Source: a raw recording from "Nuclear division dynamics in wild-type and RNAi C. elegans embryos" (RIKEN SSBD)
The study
A collection of 3D time-lapse DIC recordings of early C. elegans embryos, either wild type or with one gene silenced by RNAi, made to measure nuclear division dynamics.

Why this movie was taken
It is one recording of many, and was not chosen for what it shows, so it may be uneventful. The embryo was filmed after RNAi of ddx-23 (F01F1.7); the collection also holds another ddx-23 embryo and wild-type (N2) embryos. Imaging is label-free DIC, so there are no markers and grey levels do not report any molecule. The six panels are six focal planes of the same embryo, 3.5 µm apart, in reading order; a nucleus can pass from one panel to the next, and anything between or beyond these planes may be missed. Scale 0.158 µm per pixel. Anterior is not marked. There are 180 frames, 40 s apart, from 0 to 119.3 min; time since fertilisation is not recorded. Each frame was shrunk and divided by its median brightness, so overall brightness cannot be compared between frames. Twenty frames are missing from this copy and are black; these are gaps in the file, not events.

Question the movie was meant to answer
When and where do nuclei divide in an early embryo after ddx-23 RNAi, and does this differ from wild type?

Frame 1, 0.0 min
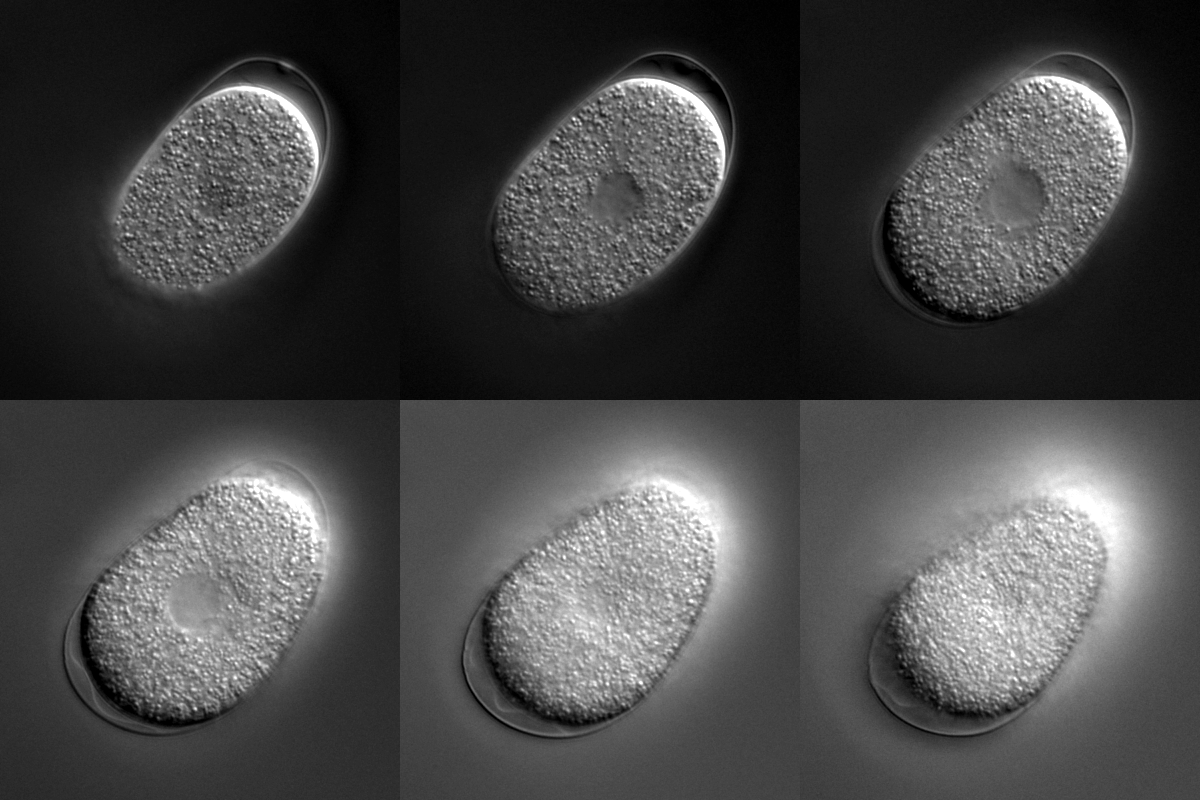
The system is a one-cell C. elegans embryo inside its eggshell, with cytoplasm packed with yolk and other granules that scatter light. Nuclei and spindles exclude these granules, so in DIC they appear as smooth areas. In normal embryos, the maternal and paternal pronuclei meet, move to the centre with the sperm-derived centrosomes and rotate onto the long axis. The spindle then shifts toward the posterior, producing a larger AB cell and a smaller P1, and AB normally divides before P1.

These first divisions run largely on maternal RNA and protein. ddx-23 encodes a DEAD-box helicase related to Prp28, which in other systems helps U6 replace U1 at the 5′ splice site. Its loss would probably act indirectly, through poorly spliced transcripts in the mother's germline or, later, in the embryo. The movie tests whether that changes the timing or place of division.

The zygote has not yet divided: no furrow crosses it, and a granule-free nuclear region lies near its centre through the three middle-upper planes. The region shifts slightly with depth, so it is probably two apposed pronuclei, one partly above the other, shortly before mitosis. A single nucleus cannot be excluded, and anterior cannot yet be assigned.

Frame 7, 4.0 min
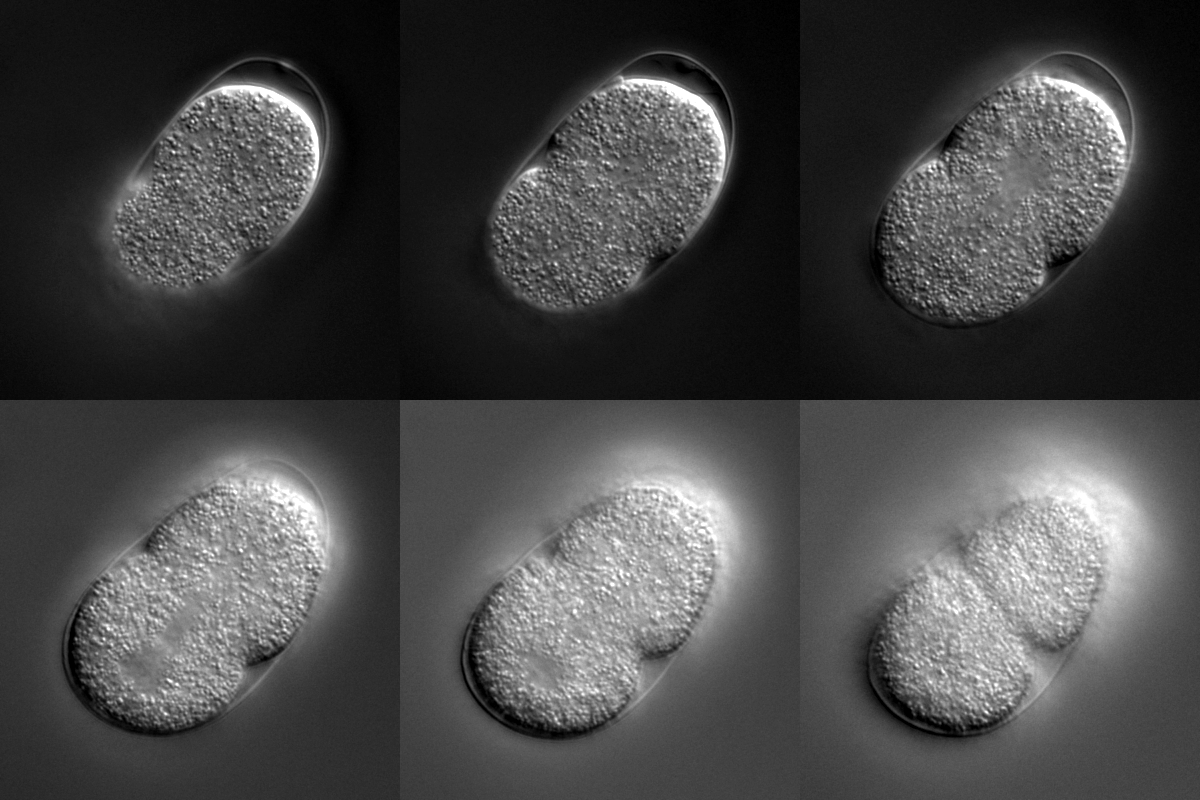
The zygote goes through its first mitosis and begins cytokinesis. The central nuclear region shrinks and loses its sharp edge by about 1.3-2.0 min, as expected when the nuclear envelope becomes permeable and granules are no longer excluded. By 2.7-3.3 min smooth areas lie apart along the long axis, so the spindle has probably elongated in anaphase, its microtubules and asters keeping yolk granules out. The two ends sit at different depths, so the spindle is tilted through the planes.

The furrow follows quickly: only a faint dent shows at 3.3 min, but 40 s later the cortex is notched on both sides, probably pulled in by an actomyosin ring placed by spindle signals. The cleft crossing the deepest plane is partly a slice near the surface; cytoplasm still connects the halves in the middle planes. The embryo also spreads into the shell space at one end. In the upper planes the half beyond that end looks larger, tentatively the future AB. ddx-23 RNAi has not blocked this division.

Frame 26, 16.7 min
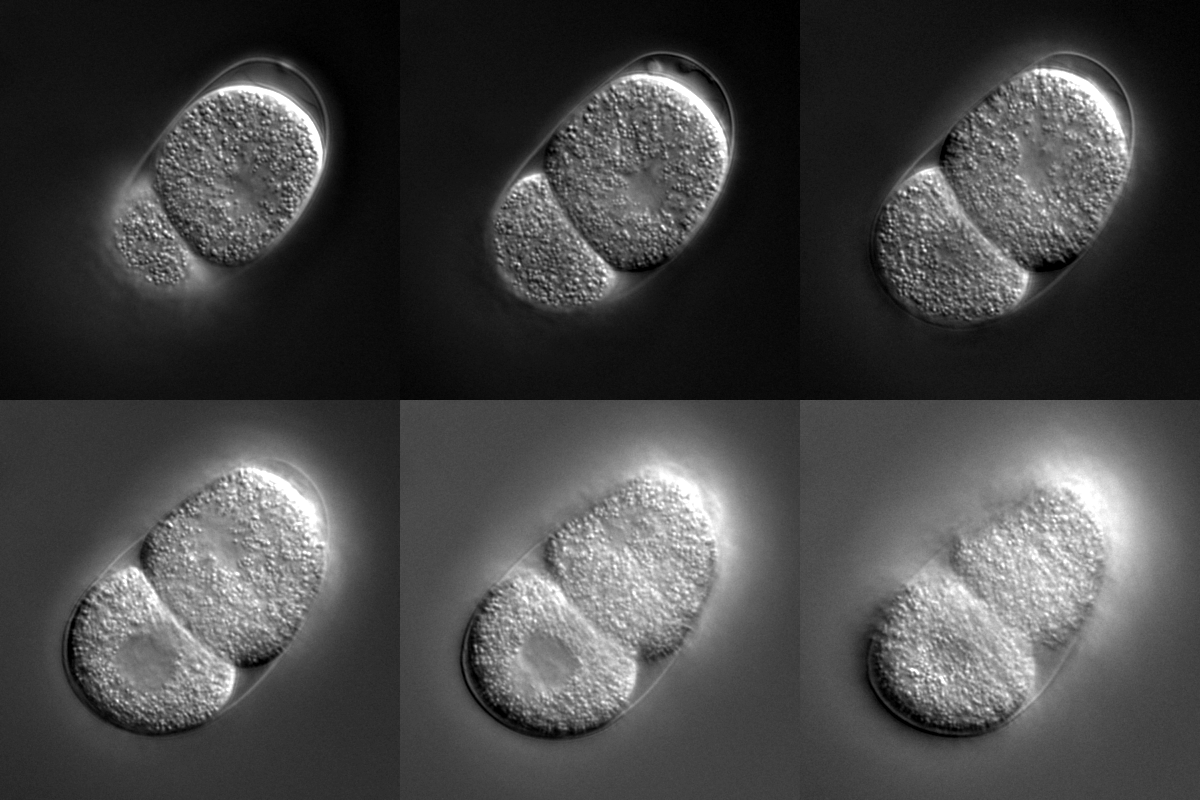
The zygote has finished cytokinesis, and its two daughters have passed through interphase out of step. A complete boundary separates them by 6.0 min. The larger cell is also the first to enter mitosis, which strengthens its identification as AB and makes the smaller cell P1, marking the posterior.

Both nuclei re-form by 8.0 min and swell, probably by importing protein while DNA replicates. AB's nucleus moves from near the boundary to mid-cell by 10.7-12.7 min, probably drawn by its centrosomes' microtubules. By 16.7 min its round outline has gone, leaving irregular smooth areas offset between planes among aligned granules: probably a tilted spindle with asters, after envelope breakdown, with no furrow yet. P1's nucleus remains bounded but looks oval, perhaps in prophase with centrosomes alongside.

AB also bulges into P1, clearly by 12.7-14.0 min, while its own nucleus is still round and bounded. Rounding therefore begins before envelope breakdown, perhaps as cortical tension rises in prophase or because AB is under higher pressure. AB-first order is normal; in wild type it reflects AB's larger size and its enrichment in mitotic-entry regulators such as PLK-1 and CDC-25 (PMC7972452). ddx-23 RNAi has not erased this asymmetry.

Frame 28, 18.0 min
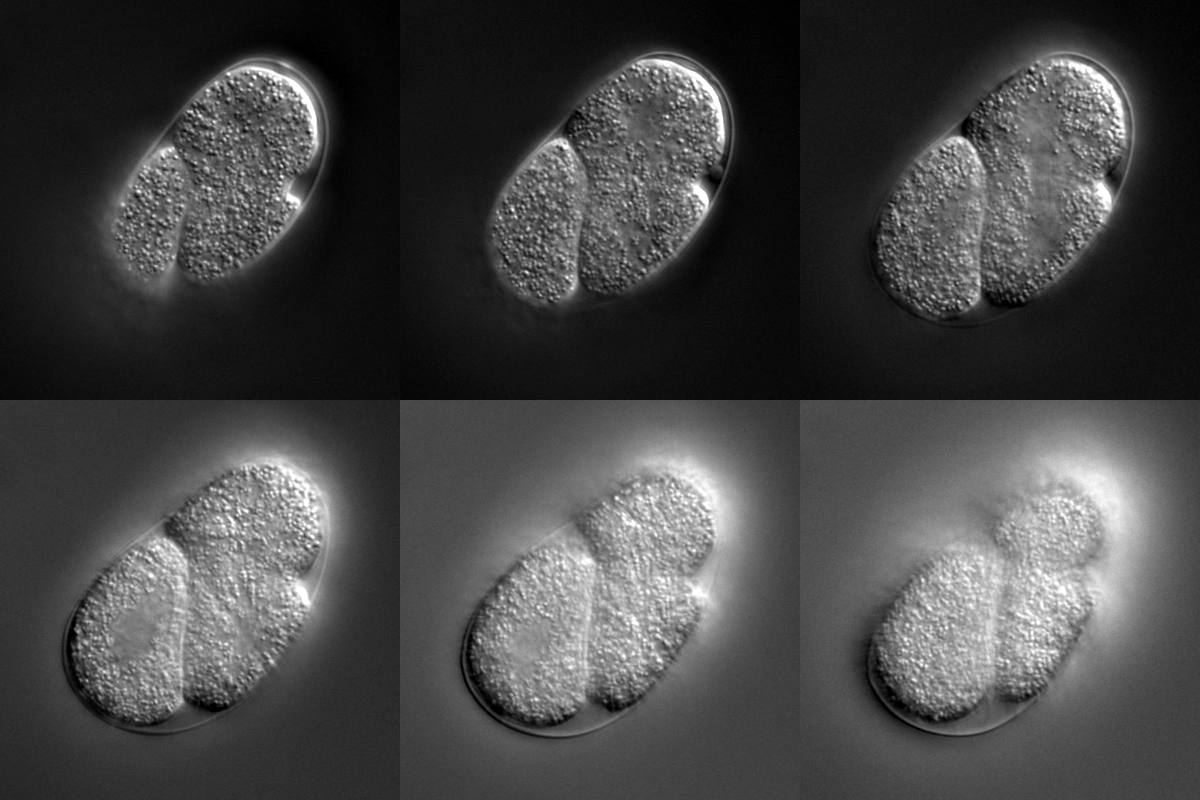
AB passes through anaphase and begins cytokinesis within 80 s, while P1 is still undivided. Two smooth areas, probably asters around the spindle poles, now lie far apart in AB. A faintly banded, granule-poor zone links them, probably midzone microtubules between the separating chromosomes. A furrow cuts in from the free side against the eggshell, but no matching notch shows on the side touching P1. The contractile ring therefore seems to be closing unevenly, perhaps because contact resists it. The cleft across the deepest plane is probably a slice near the cell surface.

AB elongates as it divides, filling the space at the anterior end and sliding along P1, whose shared boundary swings round. In wild type, such skewing within the shell sets ABa forward and ABp toward the future dorsal side; that layout seems to be forming here. P1's nuclear area is fainter and less sharply bounded, so its envelope is probably breaking down. ddx-23 RNAi has neither stopped AB's division nor visibly removed the P1 delay.

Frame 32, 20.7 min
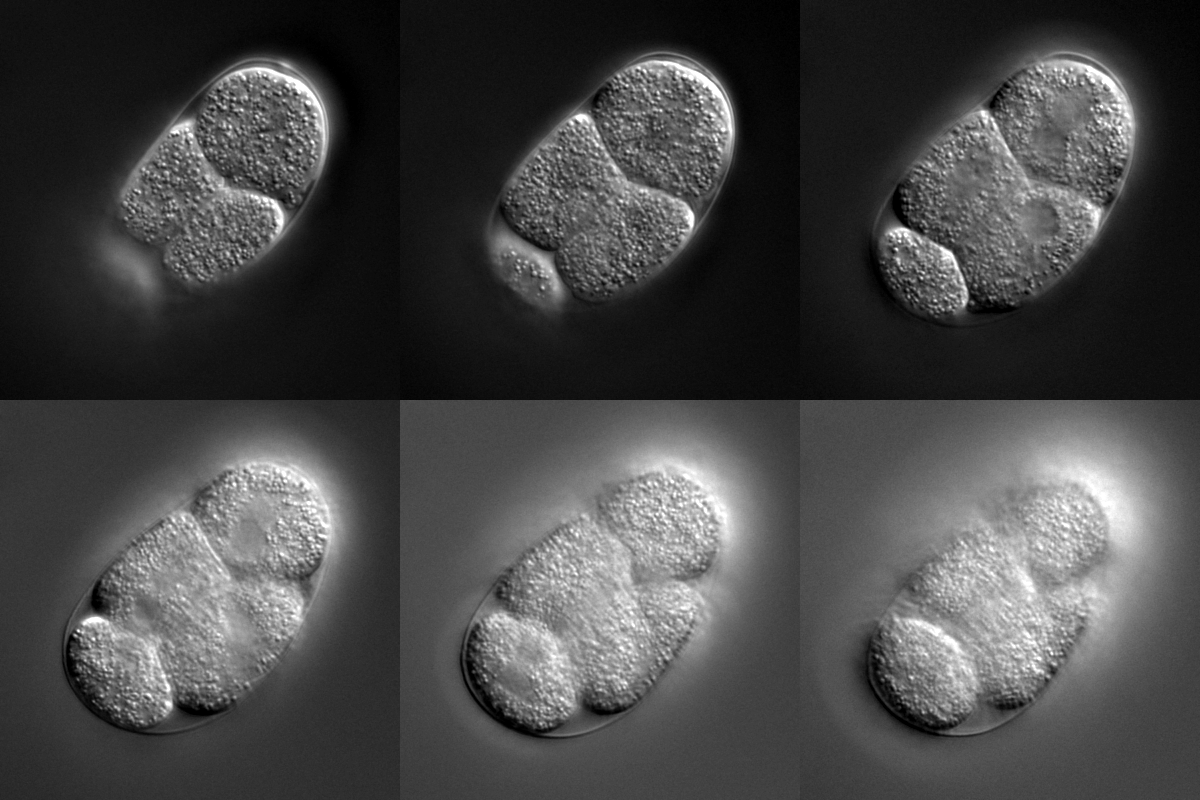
The embryo reaches the four-cell stage as AB finishes cytokinesis and P1 divides. AB's furrow already crosses the upper planes at 18.7 min, and ABa and ABp look separate by 20.0 min. By then P1 is pinching from both sides, and 40 s later a boundary separates a large EMS from a small P2 at the posterior pole. P1 therefore furrows roughly 2 min after AB (the 19.3 min frame is missing), similar to the lag reported in wild type.

P1's unequal cut along the long axis implies that its spindle aligned with that axis and sat off-centre, as PAR polarity normally directs. Smooth, rounded areas in ABp and P2 suggest nuclei re-forming; ABa's is less regular. EMS reaches forward to ABa, while P2 appears to touch ABp, giving the usual rhomboid layout. In wild type, that P2 contact delivers Notch signalling to ABp. ddx-23 RNAi has not visibly disturbed these divisions.

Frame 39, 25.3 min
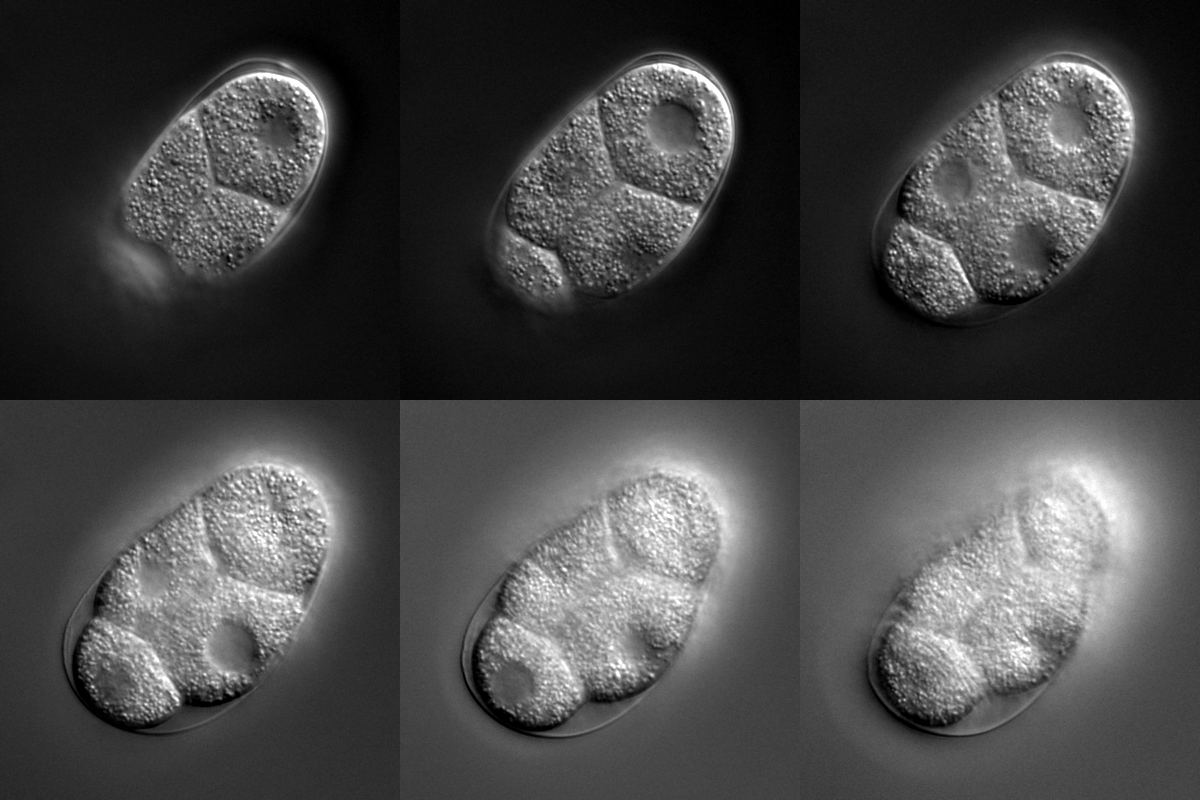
All four cells are now in interphase, rebuilding their nuclei and settling against one another. ABp's nucleus is already distinct at 21.3 min and ABa's by 22.0 min. The EMS and P2 nuclei stay smaller and become sharp only around 24.0-25.3 min, which fits P1 having divided after AB, although smaller P2 also has less cytoplasm to supply nuclear growth. The enlargement probably reflects import of protein and membrane around replicating DNA.

The AB daughters' nuclei also move: ABp's shifts away from ABa toward P2 and into deeper planes, while ABa's rises into upper planes. Centrosomal microtubules probably draw each nucleus toward its cell's centre, though some whole-cell rotation could contribute.

ABa's rounded outline flattens into straight contacts with EMS and ABp, as expected when cortical tension falls after mitosis and adhesion spreads the contacts. No nucleus has re-entered visible mitosis. Early nuclear rebuilding therefore proceeds despite ddx-23 RNAi.

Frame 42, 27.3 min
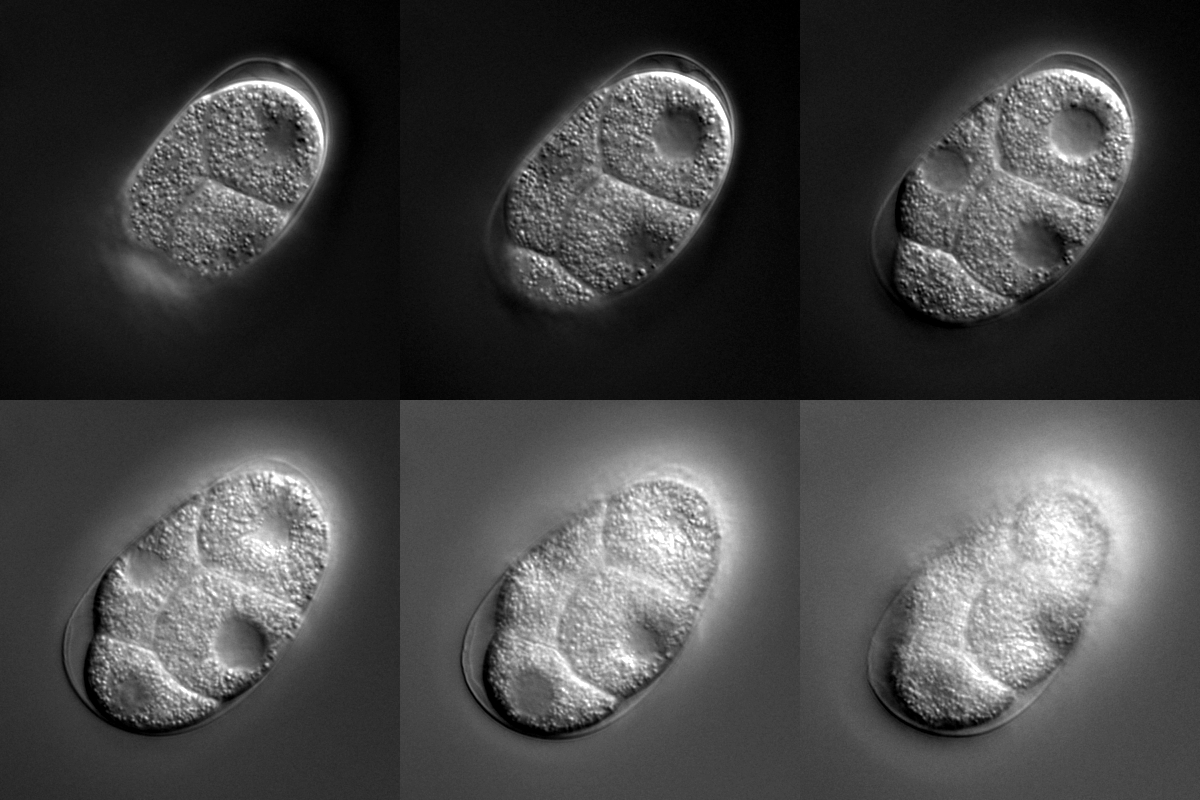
The four cells remain in interphase while they compact, widening their contacts and drawing away from the shell. P2 changes most. At 25.3 min it is a rounded cap with a cleft between it and ABp; by 26.7 min the cleft has largely closed, and P2 tapers along ABp's flank. Adhesion, probably cadherin-based, with low cortical tension at contacts and higher tension on free surfaces would do this. The shell gaps beyond ABa and beside P2 and EMS widen, so the cells are not being pushed together by swelling against the shell.

The ABp–EMS boundary also becomes clear in the middle and deep planes, bowing into EMS. ABp may be under higher pressure, although a membrane tilting upright would also sharpen this line. In wild type, P2 sends Notch signals to ABp and Wnt signals to EMS across its contacts; this movie cannot show whether either occurs.

ABa's nucleus now reaches deeper, and all four stay smooth and bounded, so none shows mitotic entry.

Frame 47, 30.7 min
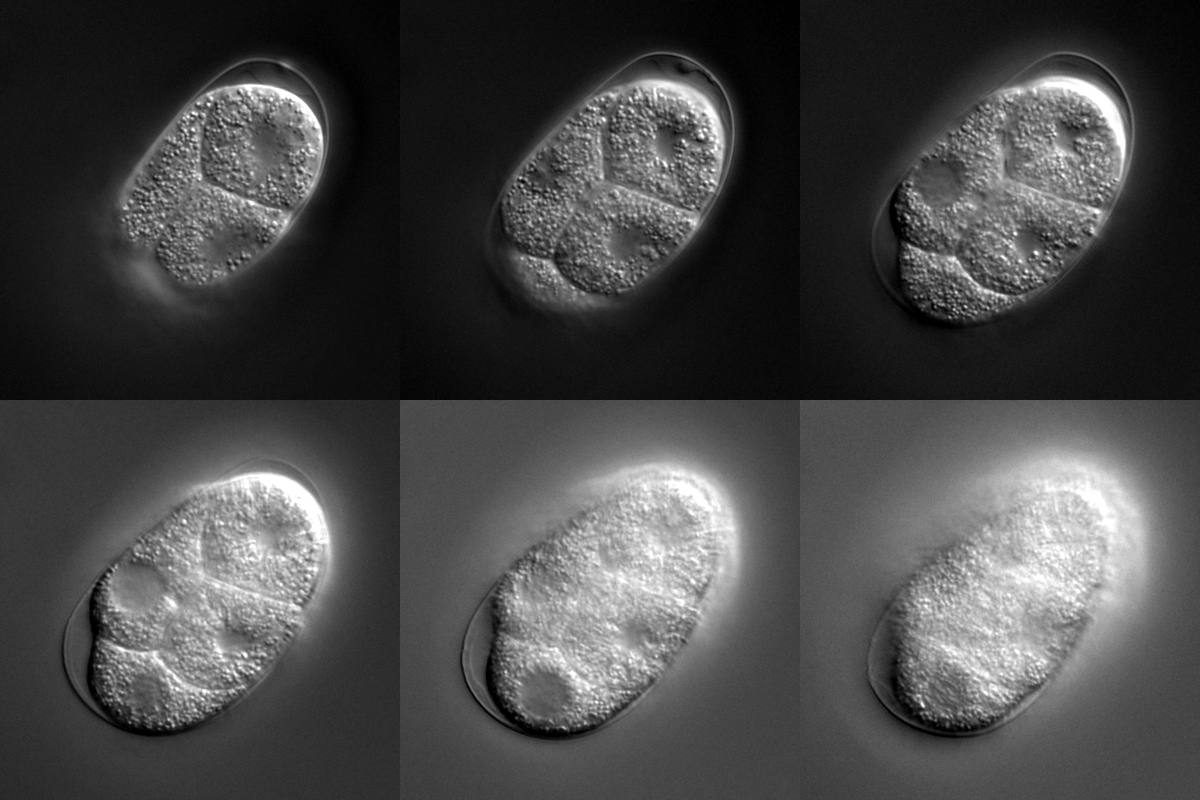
ABa and ABp enter mitosis almost together, while EMS and P2 stay in interphase or prophase. Both AB nuclei are round and sharply bounded at 28.0 min. They begin to shrink and blur from 28.7 min, and by 30.0-30.7 min only irregular smooth patches remain among the granules. Their envelopes have therefore probably broken down and spindles are assembling, but no furrow or separated spindle poles can be made out. EMS and P2 keep rounded nuclei. In wild type the AB sisters also divide together, followed by EMS and then P2, so ddx-23 RNAi has not visibly disturbed this order so far.

Between 30.0 and 30.7 min, ABp becomes rounder in the upper planes and ABa draws further from the anterior shell. Rising cortical tension in mitosis probably rounds the cells. The ABp–EMS boundary also fades from the deeper planes while EMS's nucleus becomes clearer one plane deeper, so the cells may be rolling slightly within the shell; a focus shift could contribute.

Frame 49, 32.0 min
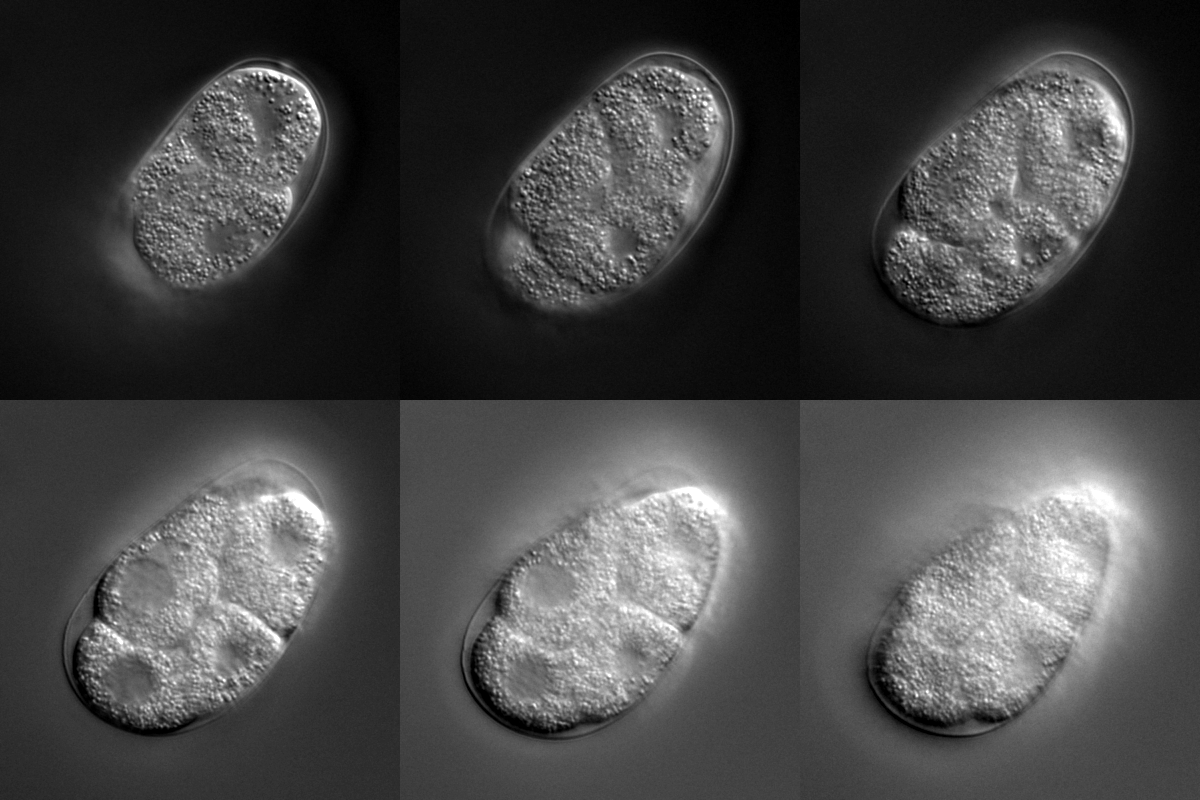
ABa and ABp are probably passing through anaphase, with both spindles running largely through the depth of the embryo. By 32.0 min each AB cell has smooth areas in the upper planes and others in deeper planes. These are probably asters and re-forming nuclear regions around well-separated poles, although planes 3.5 µm apart cannot trace a spindle continuously. In wild type the AB sisters likewise divide roughly across the future left–right axis, at right angles to AB's own division.

The cells also change shape. ABa extends into the anterior shell space in the upper planes, and the ABa–ABp boundary fades from the second and third planes but sharpens in the deepest ones. Spindle elongation and cortical contraction probably push the cells along the shell, with some rolling. The embryo's side draws inward near their junction, but no complete furrow can be identified.

EMS's nucleus lies deeper and, like P2's, remains round and bounded, so the AB-first order still holds after ddx-23 RNAi.

